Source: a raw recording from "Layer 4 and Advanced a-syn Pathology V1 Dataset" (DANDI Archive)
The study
Alpha-synuclein preformed fibrils (PFFs), which seed Lewy-like aggregates, were injected into mouse primary visual cortex (V1). Neuronal calcium was then imaged in vivo, in layer 4 at 3-6 months after injection and in another mouse line at a later stage.

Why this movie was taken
It is one of many runs collected to follow V1 activity over months. Live Scnn1a-Cre:GCaMP8s mouse 1805, 6 months after injection; the file does not say whether it received fibrils or was a control. The run is labelled DG, read as drifting gratings; stimulus times are not stored. Two-photon imaging of GCaMP8s, targeted mainly to layer 4 excitatory neurons; it brightens when they fire and does not label aggregates. Left: fluorescence, fixed contrast. Right: same field, dF/F above each pixel's 30th percentile in this clip, 0% (black) to +49% (white); fine speckle is noise, embossed edges are tissue motion. Raw frames 880-1479 of 1500 (10 per s), 4 averaged per frame: 150 frames, 0-59.6 s of clip time. Rigidly aligned, smoothed, downsized; brief events are blurred and falls below baseline are not shown. No scale; orientation may be rotated or mirrored. Not chosen for its content; may be uneventful.

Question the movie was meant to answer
Which cells, if any, change in fluorescence during the run, when, and are any changes shared between cells?

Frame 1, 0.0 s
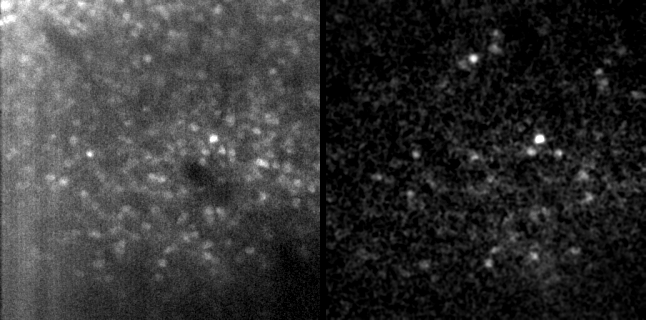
Layer 4 excitatory neurons of the mouse's primary visual cortex fill this field as scattered small somata. They are the main cortical targets of visual thalamic axons, excite one another locally, and pass the signal mostly up to layer 2/3. When one fires, calcium enters through voltage-gated channels and binds GCaMP8s, so the cell brightens within a fraction of a second and dims as calcium is cleared. In mouse V1 generally, a drifting grating drives mainly neurons whose receptive field and preferred orientation or direction match it, so sparse responses that change with the stimulus are expected. The wider study asks whether seeded alpha-synuclein pathology alters this activity; this mouse's treatment is unknown and aggregates are not labelled.

The population is already sparsely active as the clip opens. One soma beside the dark, unlabelled gap, probably a blood vessel, is far above its own baseline, with two close neighbours raised more weakly; another strongly active cell lies well away from them, and a few dimmer ones are scattered elsewhere. Most visible somata stay near baseline. One cell is bright in raw fluorescence but only slightly raised in dF/F, suggesting high indicator content or sustained calcium. A shared stimulus could explain the co-active cells, but one frame cannot separate that from chance overlap.

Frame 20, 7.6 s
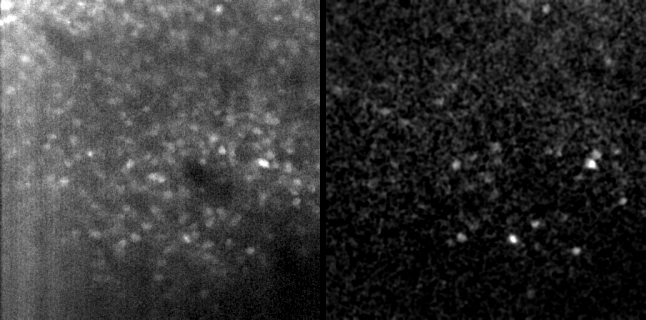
Activity passes from one small set of layer 4 neurons to another, with a lull between. The strongly active soma beside the gap holds through a brief broad lift at 1.2 s, when a soma below the gap also fires, and is near baseline by 2.4 s; the distant active cell fades more slowly. Both falls fit firing that slowed or stopped while calcium was pumped out and GCaMP8s released it. From 2.8 s several neurons in one part of the field, far from the gap, rise together, peaking by 3.6 s with a diffuse lift around them that is receding at 4.0 s. That suggests shared local input including neuropil.

By 5.2 s the population is nearly quiet. Another lift builds from 6.8 s, led by a soma on the gap's far side, and by 7.6 s a different set is active: a bright soma with a dimmer neighbour on one flank of the gap, and several scattered cells below it. One of these was already raised at 5.2 s, so the group did not all start together. Changing grating direction could drive this turnover, but so could spontaneous or behaviour-linked activity.

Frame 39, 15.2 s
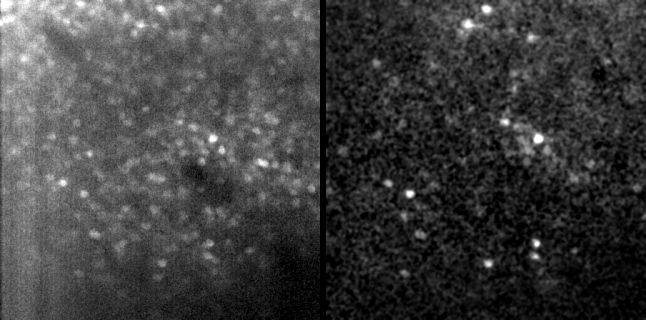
Layer 4 firing rises and falls across the population, and some neurons rejoin with different partners. By 8.8 s most of the active set is near baseline, but one cell below the gap stays raised through 10.0 s, when the soma on the gap's flank brightens again after its dip. That return suggests renewed firing rather than slow calcium clearance.

From 10.4 s many scattered cells and the diffuse background rise together, peaking at 10.8 s. A cell far to one side of the gap leads through 11.2 s, then weakens, and a second short lift at 12.0 s is led by a different soma just above the gap. After a near-silent 14.0 s, a broader set is active by 15.2 s: its strongest soma, at the gap's edge, was also raised at 11.2 s, and two other members were already up at 14.0 s.

Broad lifts peaking near 3.6, 7.2, 10.8 and 15.2-15.6 s hint at a rhythm of roughly 4 s. Repeated gratings could drive shared thalamic input while tuning selects the cells, but arousal remains possible.

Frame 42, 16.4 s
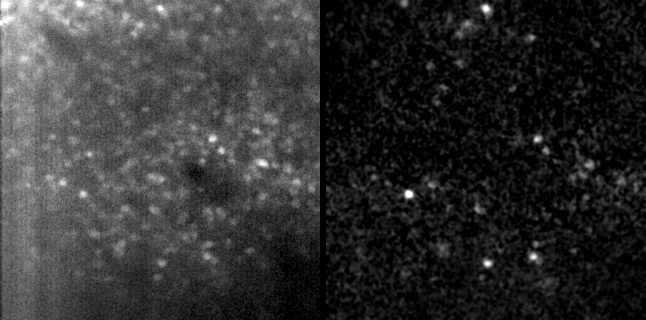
The shared rise is breaking up, with layer 4 neurons leaving it on their own schedules. The diffuse signal, probably from many axons and dendrites, is still up at 15.6 s but largely gone by 16.0 s, while several somata stay bright. The brightest soma at the gap's edge holds through 16.0 s, then weakens. Its close neighbour and a small cluster farther along join at 15.6 s and are fading by 16.4 s, whereas a cell on the gap's other flank has already dropped out.

Far from these, one soma stays strongly raised throughout, and another below it also persists, so continued firing is more likely than slow calcium clearance alone. In a close pair below the gap, one cell fades as the other brightens. Such opposite changes are hard to explain by a common focus shift. Brief shared input followed by cell-specific firing, perhaps set by tuning, would fit, but without stimulus times that is a guess.

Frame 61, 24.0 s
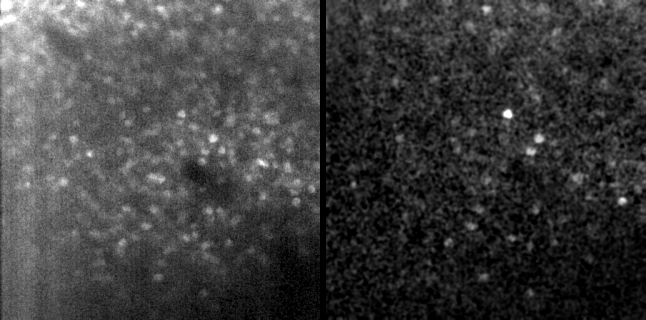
Successive waves of activity recruit largely different layer 4 neurons. By 17.6 s the earlier set is almost silent, including the distant soma that had stayed bright, so whatever kept it firing ended within about a second. From 18.4 s a soma on one flank of the gap rises strongly, probably the cell noted at the start for its high raw fluorescence. That rise argues against a saturated indicator and favours high GCaMP8s content. By 20.0 s it has weakened. A smaller lift follows at 20.4-20.8 s, led by a soma on the gap's rim; a cell below the gap joins it, stays strong through 21.6 s with two dimmer companions, and is still slightly raised at 22.8 s.

Diffuse signal returns from 23.2 s. By 24.0 s a soma above the gap is newly bright, and the familiar gap-edge soma and a close neighbour, both weakly up at 22.8 s, have strengthened. The lifts at 18.4-18.8 and 23.2-24.0 s fit the proposed rhythm, whereas the one at 20.8 s is an extra. Changing gratings could select these sets by tuning, as could spontaneous activity.

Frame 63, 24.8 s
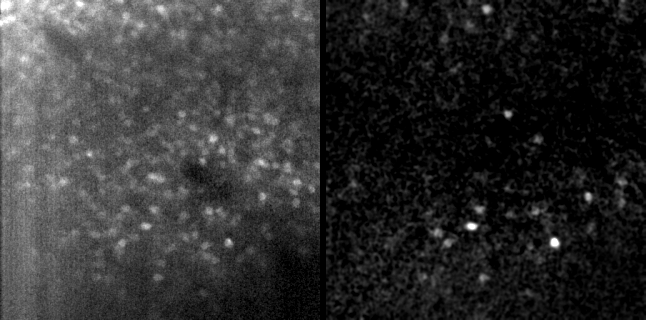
Layer 4 activity hands over from one set of neurons to another in under a second, and the new set lies mostly below the gap. The gap-edge soma's close neighbour dims sharply by 24.4 s, the gap-edge soma itself dims, and the soma above the gap fades more gradually through 24.8 s. The different decay rates may mean that firing stopped at different times, or that the brighter cell had more calcium to clear.

Meanwhile two separated somata below the gap strengthen at 24.4 s and become the brightest cells at 24.8 s. One was already weakly raised at 24.0 s, the other less so. Another cell to the side also rises while a nearby one fades. Diffuse signal collapses in the upper field but lifts slightly below the gap at 24.4 s, so surrounding processes probably join the shift, and a uniform brightness change cannot explain it. Staggered responses to one grating, including tuning to its drifting phase or its offset, could produce this order, but so could spontaneous activity.

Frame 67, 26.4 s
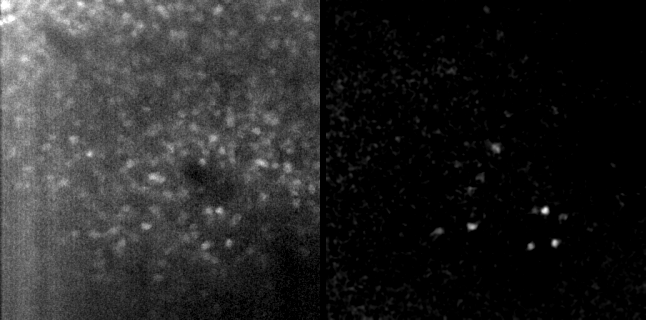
A small group of layer 4 neurons below the gap keeps firing while the surrounding tissue goes quiet. The diffuse signal falls to almost nothing by 25.6 s, and the soma above the gap and the cell off to the side drop out with it. The two somata that led at 24.8 s stay strong through 25.6 s, then weaken gradually, one more than the other. Two cells join them: a neighbour of one leader rises from 25.2 s, peaks near 25.6 s and is fading by 26.4 s, while one member of a different close pair, nearer the gap than the pair seen near 16 s, brightens by 25.6 s and is still strong at 26.4 s. Its partner stays only weakly raised, so being adjacent does not ensure equal drive.

New rises against a falling background argue for cell-specific spiking, probably kept going by matched tuning or local recurrent excitation. A soma on the gap's other side starts to rise at 26.0–26.4 s, perhaps beginning another turnover.

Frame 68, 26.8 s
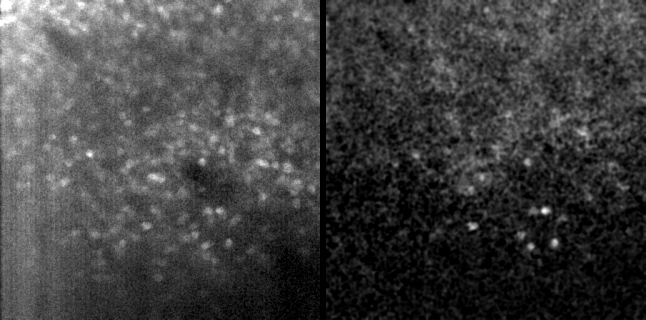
Diffuse signal returns abruptly across the tissue above and around the gap, within 0.4 s of near-silence, while the group below the gap is still active. The surge probably reflects axons and dendrites taking up shared input; it is strongest in the upper field and weak lower down. The cell pattern stays in place and many more somata gain contrast than lose it, so movement or a focus shift is unlikely to be the main cause. In layer 2/3 of mouse V1, gratings drive neuropil more reliably than single somata (PMC5519560).

A few cells stand out from the haze. A soma on the gap's rim brightens, though not the gap-edge cell seen earlier; a cell farther to that side rises, and below the gap a new cell appears beside neurons that stay bright. The member of the close pair that joined late also persists, so the old set overlaps the new rise. The soma on the gap's other flank no longer stands out from the haze. Coming about 4 s after the lift that began at 23.2 s, this surge fits the earlier spacing.

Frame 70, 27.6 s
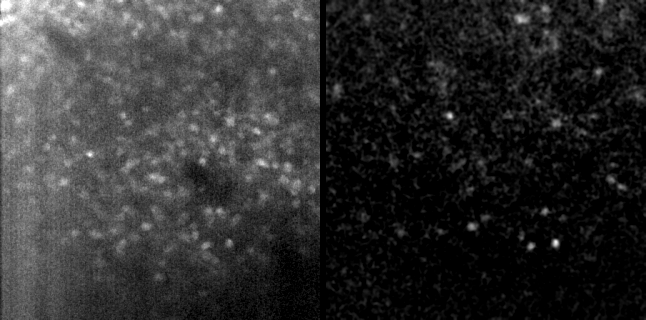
The shared lift lasts less than a second and leaves a few layer 4 neurons active across a wider area. Diffuse signal is still high in the upper field at 27.2 s but mostly gone by 27.6 s. The soma on the gap's rim stays up at 27.2 s, then falls with the haze, while the cell farther to its side has already faded.

Other somata outlast it: one high above the gap and another nearer it emerge at 27.2 s and remain, weaker, at 27.6 s. A third, above the gap's opposite flank, strengthens as the haze disappears, which favours its own firing over a field-wide brightness change. The haze is probably brief axonal and dendritic activity, because tissue position barely changes during it.

Below the gap, the brightest soma and two others persist, but the late-joining member of the close pair drops sharply and the newest cell fades. Their independent timing suggests cell-specific drive, perhaps tuning.

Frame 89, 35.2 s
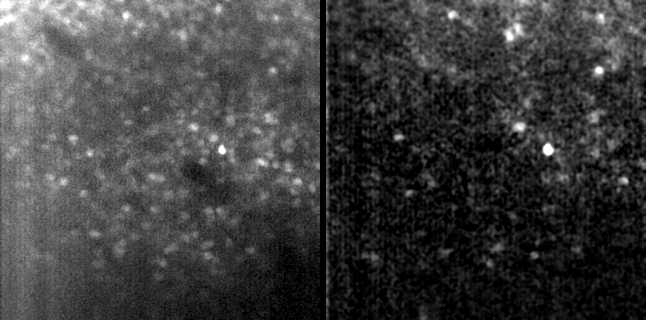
A long-firing pair of layer 4 neurons below the gap winds down, and two further shared lifts recruit largely different cells. The pair, one of the 24.8 s leaders and its neighbour, stays strong at 28.8 s while almost everything else is quiet, with the weaker member catching up to the stronger; both have dropped by 30.0 s but stay weakly raised into the next lift. That far outlasts the haze of the previous lift, so renewed spiking explains it better than leftover calcium.

Diffuse signal rises widely from 30.4 to 31.2 s, first in the upper field and later below the gap, then recedes. One soma high on the far side of the gap brightens with it, dips at 32.8 s, and is strong again at 34.0 s while most others are silent, so it does not simply follow the shared input.

From 34.4 s haze returns, peaking at 35.2 s and strongest in the upper field. A soma just above the gap jumps from weak at 34.0 s to the strongest signal by 34.8 s, probably a burst of spikes, alongside a neighbour and a pair farther up. Lifts near 27, 31 and 35 s strengthen the case for a 4 s rhythm, perhaps grating-driven.

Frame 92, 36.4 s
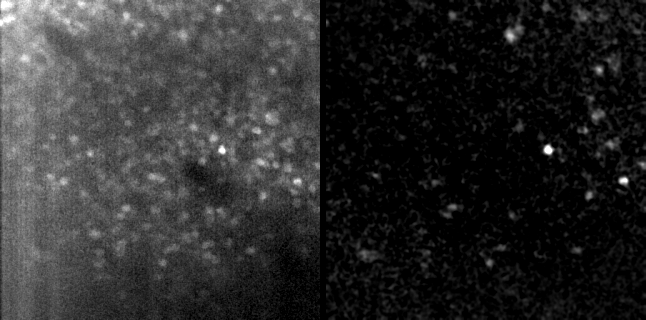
The shared lift again breaks up cell by cell, as some layer 4 neurons go quiet while others strengthen their firing. Diffuse signal recedes over about a second and is nearly gone by 36.4 s. The soma just above the gap stays the strongest throughout, so it probably kept spiking beyond its initial burst, although the dF/F display is clipped and could hide a partial decline. Its neighbour fades steadily, and a soma high on the far side of the gap weakens after 35.6 s. The pair farther up fades less.

A cell well to the side of the gap does the opposite, climbing from moderate at 35.6 s to strong at 36.0–36.4 s; it had been rising since about 34.4 s. One nearby cell is clearest at 36.0 s and already dimming at 36.4 s, when another, nearer the gap, stands out. These rises against falling haze favour cell-specific firing over a focus shift. Different preferences for a grating's drifting phase could stagger them, but that is a guess.

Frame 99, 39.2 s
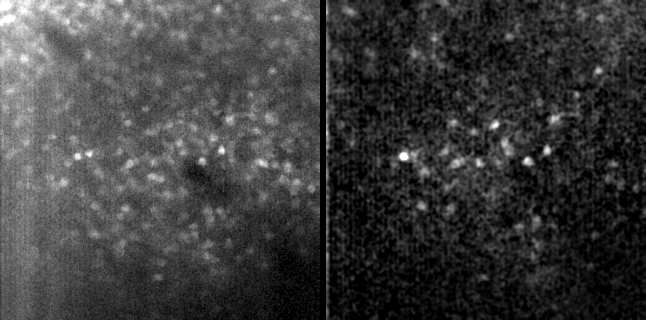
A distant layer 4 neuron starts firing between shared lifts, and the next lift then recruits a largely new set of cells. The soma just above the gap and the cell well to its side stay strong through 36.8 s, then decline, the side cell to a weak signal by 38.4 s. As they weaken, the rim soma at the gap's edge rises at 37.2 s. At 37.6 s a cell far across the field jumps from barely raised to the strongest signal, while its close neighbour, moderately up 0.4 s earlier, does not follow it. The leader remains strong through the near-silent 38.4 s, so its activity is not simply a product of the diffuse signal.

That diffuse signal surges at 38.8 s, and by 39.2 s many somata between the distant cell and the gap stand out, with the rim soma stronger again. These discrete somata suggest shared input plus local spiking. Lifts near 27, 31, 35 and 39 s strengthen the 4 s rhythm, consistent with repeated gratings, though stimulus timing is unknown.

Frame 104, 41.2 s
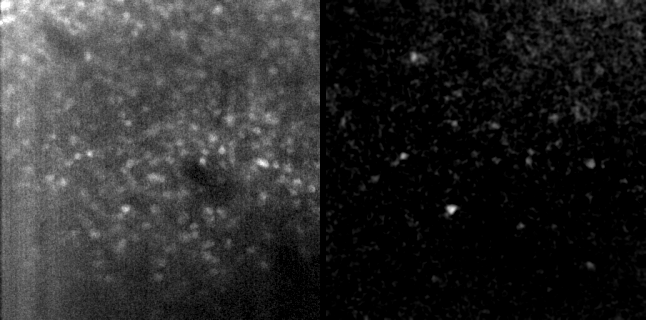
The shared lift decays over about two seconds, and layer 4 firing narrows to a few neurons that were not its leaders. The diffuse signal is still broad at 39.6 s and much weaker by 40.0 s, while many discrete somata outlast it and fade gradually through 40.8 s. The distant cell stays the strongest until 40.4 s, then falls to a faint signal by 41.2 s, ending about three seconds of activity that probably needed repeated spiking.

Other cells join late. The soma on the gap's flank with high raw fluorescence peaks at 40.0 s, then weakens, and two neighbours below the gap are clearest at 39.6–40.0 s. A soma between the distant cell and the gap, but lower, strengthens from 39.6 s and dominates at 41.2 s, while another high in the field emerges at 40.4 s and persists. Rises in a quieting field favour cell-specific drive over a focus shift. Staggered tuning to one grating could explain the order, but that remains a guess.

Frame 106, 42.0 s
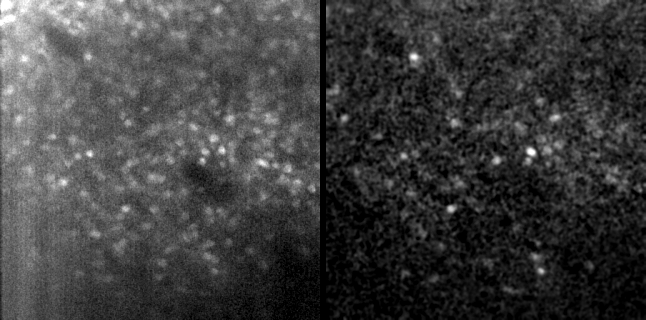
Another broad rise begins while two layer 4 neurons from the previous one are still active, so the sets overlap. The diffuse signal returns at 41.6 s, mainly above the gap, and by 42.0 s reaches most of the field. A soma just above the gap jumps from weak to strong within 0.4 s and leads at 42.0 s, probably a burst of spikes. It is a close neighbour of the gap-edge soma, and not the cell that led at 35.2 s, which is raised more weakly beside it. A neighbour to its side brightens with it, and a close pair far below the gap is clear by 42.0 s, one member brighter.

The cell that dominated at 41.2 s weakens but persists, while the one high in the field strengthens. The flank cell with high raw fluorescence dims as somata nearer the gap sharpen, which points to cell-specific drive under the shared haze. Coming only about 3 s after the 38.8 s onset, this rise is early for a strict 4 s rhythm; movement, arousal or spontaneous activity could explain it.

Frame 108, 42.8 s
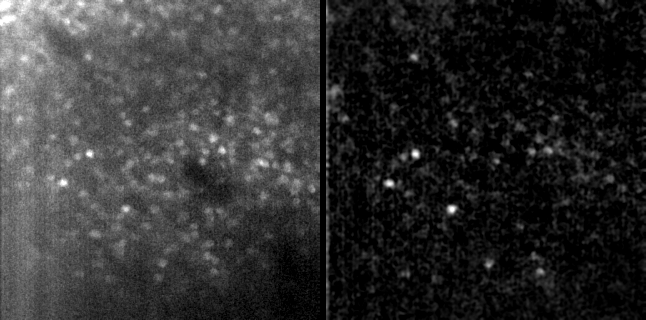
The lift collapses within about 0.8 s, and layer 4 firing moves from the cells around the gap to a few neurons well off to one side. The diffuse signal is still present at 42.4 s but mostly gone by 42.8 s. The soma just above the gap weakens at each step, while its side neighbour holds longer and ends slightly brighter, so its 42.0 s burst was probably brief.

Two cells far from the gap, spaced well apart, do the opposite. One is modestly raised at 42.4 s, the other less, and both are among the strongest at 42.8 s. The second is the close neighbour of the cell that led at 37.6 s, so adjacent neurons here take the lead at different times. The soma that dominated at 41.2 s strengthens again after its dip, suggesting renewed spiking, and another appears below the gap at 42.8 s. The cell high in the field weakens.

Sharp rises in selected somata against falling haze favour cell-specific drive. Delayed tuned responses or local recurrent excitation could explain the handover.

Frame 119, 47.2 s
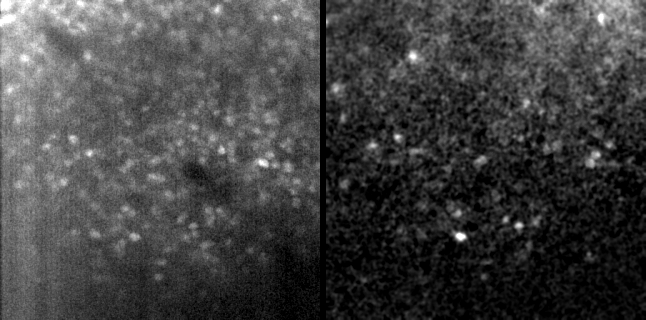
Another shared lift, then a quiet spell with only a few layer 4 neurons firing, precede the next strong rise. Haze returns at 43.6 s, barely a second after the last one ended, and peaks at 44.0 s at about the same strength, highest in the upper field. Of the three leaders at 42.8 s, one stays strong through it, one dips and rebounds with it, and the third weakens; all are down by 44.4–44.8 s. The cell high in the field peaks at 44.0–44.4 s.

At 44.8 s, with the haze gone, a soma near the high-fluorescence flank cell and a cell far across the field jump together from near baseline. Both stay strong past 46 s, which probably needed repeated spiking, and their shared onset at a distance suggests common input.

A soma below the gap is also active by 45.2 s, dips at 46.4 s and is strongest at 47.2 s, as strong haze returns. The flank cell and its neighbour then brighten while the nearby soma weakens, a handover that a uniform brightness change cannot explain. Lifts near 39, 44 and 47 s keep to roughly 4 s on average, with the one at 42 s as a possible extra.

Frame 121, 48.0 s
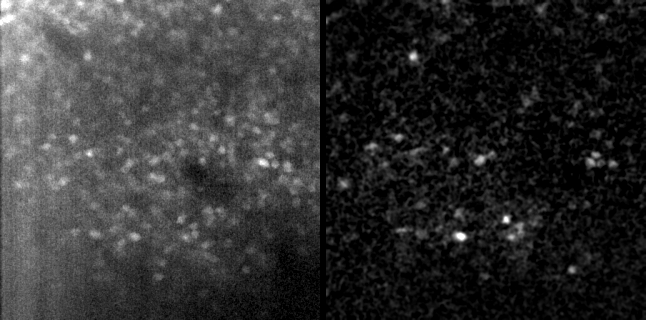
The shared lift collapses within about 0.8 s, leaving a scattered set of layer 4 neurons still active, mostly around and below the gap. The diffuse signal weakens by 47.6 s and is almost gone at 48.0 s, taking a soma high in the field with it. The strongest soma below the gap barely changes, and the distant cell far above the gap fades only slightly, so both probably kept spiking after the shared input ended, though the clipped display could hide a small decline.

Elsewhere, cells trade places. Below the gap, one soma weakens while its close neighbour strengthens step by step, and a lone cell farther down climbs from near baseline. The high-fluorescence flank cell stays up and is joined at 47.6 s by another neighbour, while a soma on the gap's opposite side sharpens. These rises against a darkening field favour cell-specific drive. Staggered grating responses or local recurrent excitation could explain them, as could spontaneous firing.

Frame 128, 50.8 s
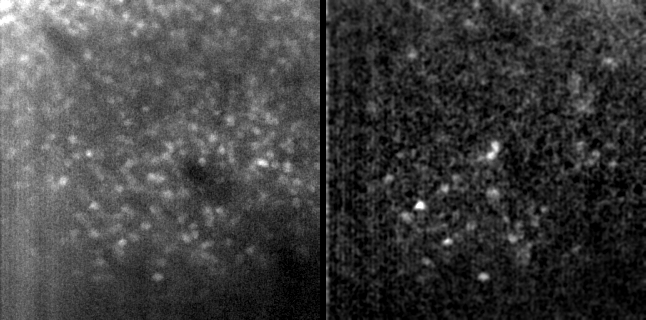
Layer 4 neurons build a new active set in a nearly silent field, more than a second before the next diffuse rise. The previous set drops out first: most somata dim sharply by 48.4 s. The strongest cell below the gap holds at 48.4 s, then fades by 48.8 s, while the distant cell far above the gap stays up through 48.8 s before weakening.

A soma just above the gap, on its far flank and not one of the earlier leaders there, is already rising at 48.8 s, is bright by 49.6 s and dominates at 50.0 s, while several cells around and below the gap rise more weakly. Because the background is dark, these early rises probably reflect cell-specific spiking.

Haze then spreads from the upper field at 50.4 s and broadens at 50.8 s, when scan-like striping may add to it. A low soma jumps from weak to strong at 50.4 s, another below the gap strengthens in steps to become strongest, and the leader's close neighbour joins late while a different cell below drops. The onset, about 3.5 s after the last, fits the rhythm, but the early starters need not share its trigger.

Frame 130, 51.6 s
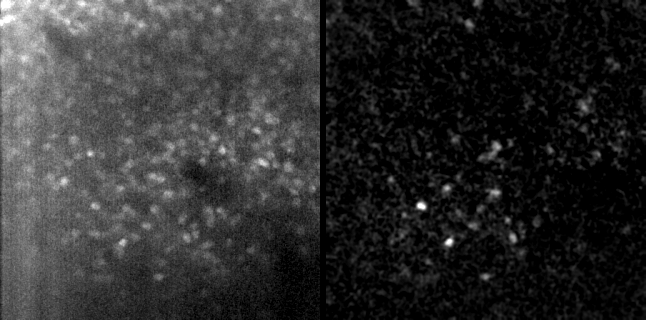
The shared lift fades within about 0.8 s and leaves layer 4 firing concentrated in two neurons below the gap. The diffuse signal is weaker at 51.2 s and nearly gone by 51.6 s. The strongest soma stays bright throughout, while a second one farther below it brightens in the darkening field. Both probably kept spiking after the shared input ended, although the clipped display could hide a partial fall in the first.

The early starters go the other way: the soma just above the gap and its close neighbour dim stepwise, and the low soma that jumped up at 50.8 s is already fading. A brief burst would explain the low cell. A hazy patch far on the gap's other side is clearest at 51.2 s and outlasts the wider haze, so it may be local axons and dendrites or out-of-focus cells.

These opposite changes again favour cell-specific drive over focus shift, whether from grating tuning or from recurrent or spontaneous activity.

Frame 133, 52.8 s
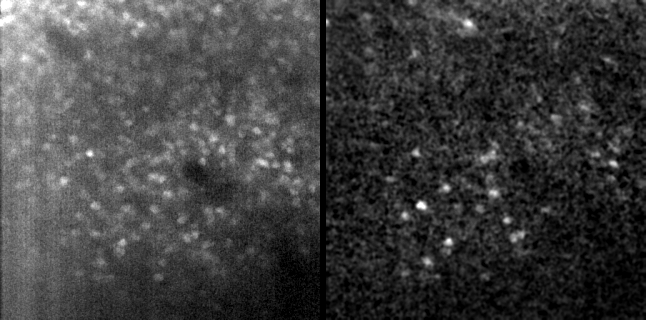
Layer 4 neurons rebuild a broader active set around one cell that never stopped firing. The strongest soma below the gap stays bright for the whole interval, so it probably kept spiking. Its partner farther below dips to moderate by 52.4 s, then partly recovers, which fits renewed spiking.

Others come and go. Cells on the gap's flank sharpen at 52.0 s; a close pair below the gap peaks at 52.4 s and is dimmer by 52.8 s. By then a neighbour of the strongest soma, a cell lower down, and one well off to its side stand out, the last also brighter in raw fluorescence. A soma high in the field strengthens too.

A broad lift spreads from 52.4 s and by 52.8 s is as strong as the one at 50.8 s. A brief image shift smears shapes sideways at 52.4 s but is over by 52.8 s and cannot easily explain the selective rises. Starting only about 2 s after the previous lift, this one falls outside the 4 s rhythm; spontaneous or arousal-linked input is possible.

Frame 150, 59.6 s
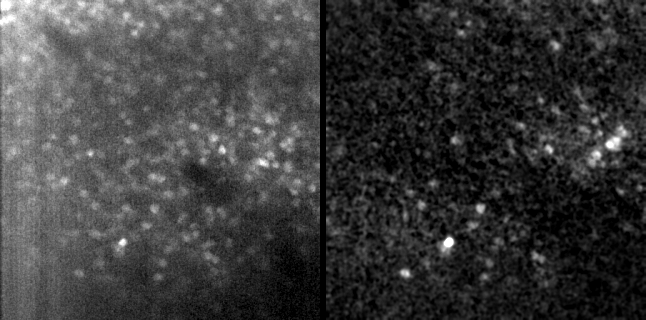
Layer 4 now stays active between shared lifts, and a local cluster beyond the gap's high-fluorescence flank builds within that raised activity. After 52.8 s the field no longer falls near silence, more somata are raised together than before, and the lifts at 56.4 and 58.8 s are the broadest of the clip. Raw fluorescence rises too, by about 5%. Stronger arousal or a more effective stimulus could do this, but neither is recorded.

In the cluster, one soma rises at 54.0 s and stays up; by 57.2 s neighbours and surrounding haze have joined, and the core is still strong at 59.6 s. Lasting over five seconds, this probably needs repeated spiking, perhaps from shared receptive-field input plus local recurrent excitation.

Elsewhere, the long-active soma below the gap weakens briefly at 54.0 s, is strong again at 54.4–55.2 s, then declines. Several cells high in the field peak around 55.2–56.0 s. The partner farther below the gap stays moderately active in repeated rises, then jumps to the strongest signal by 59.2 s, probably a new burst.

Over the whole clip the lifts recur about every 4 s with extras between. Nothing here separates fibril effects from normal activity.

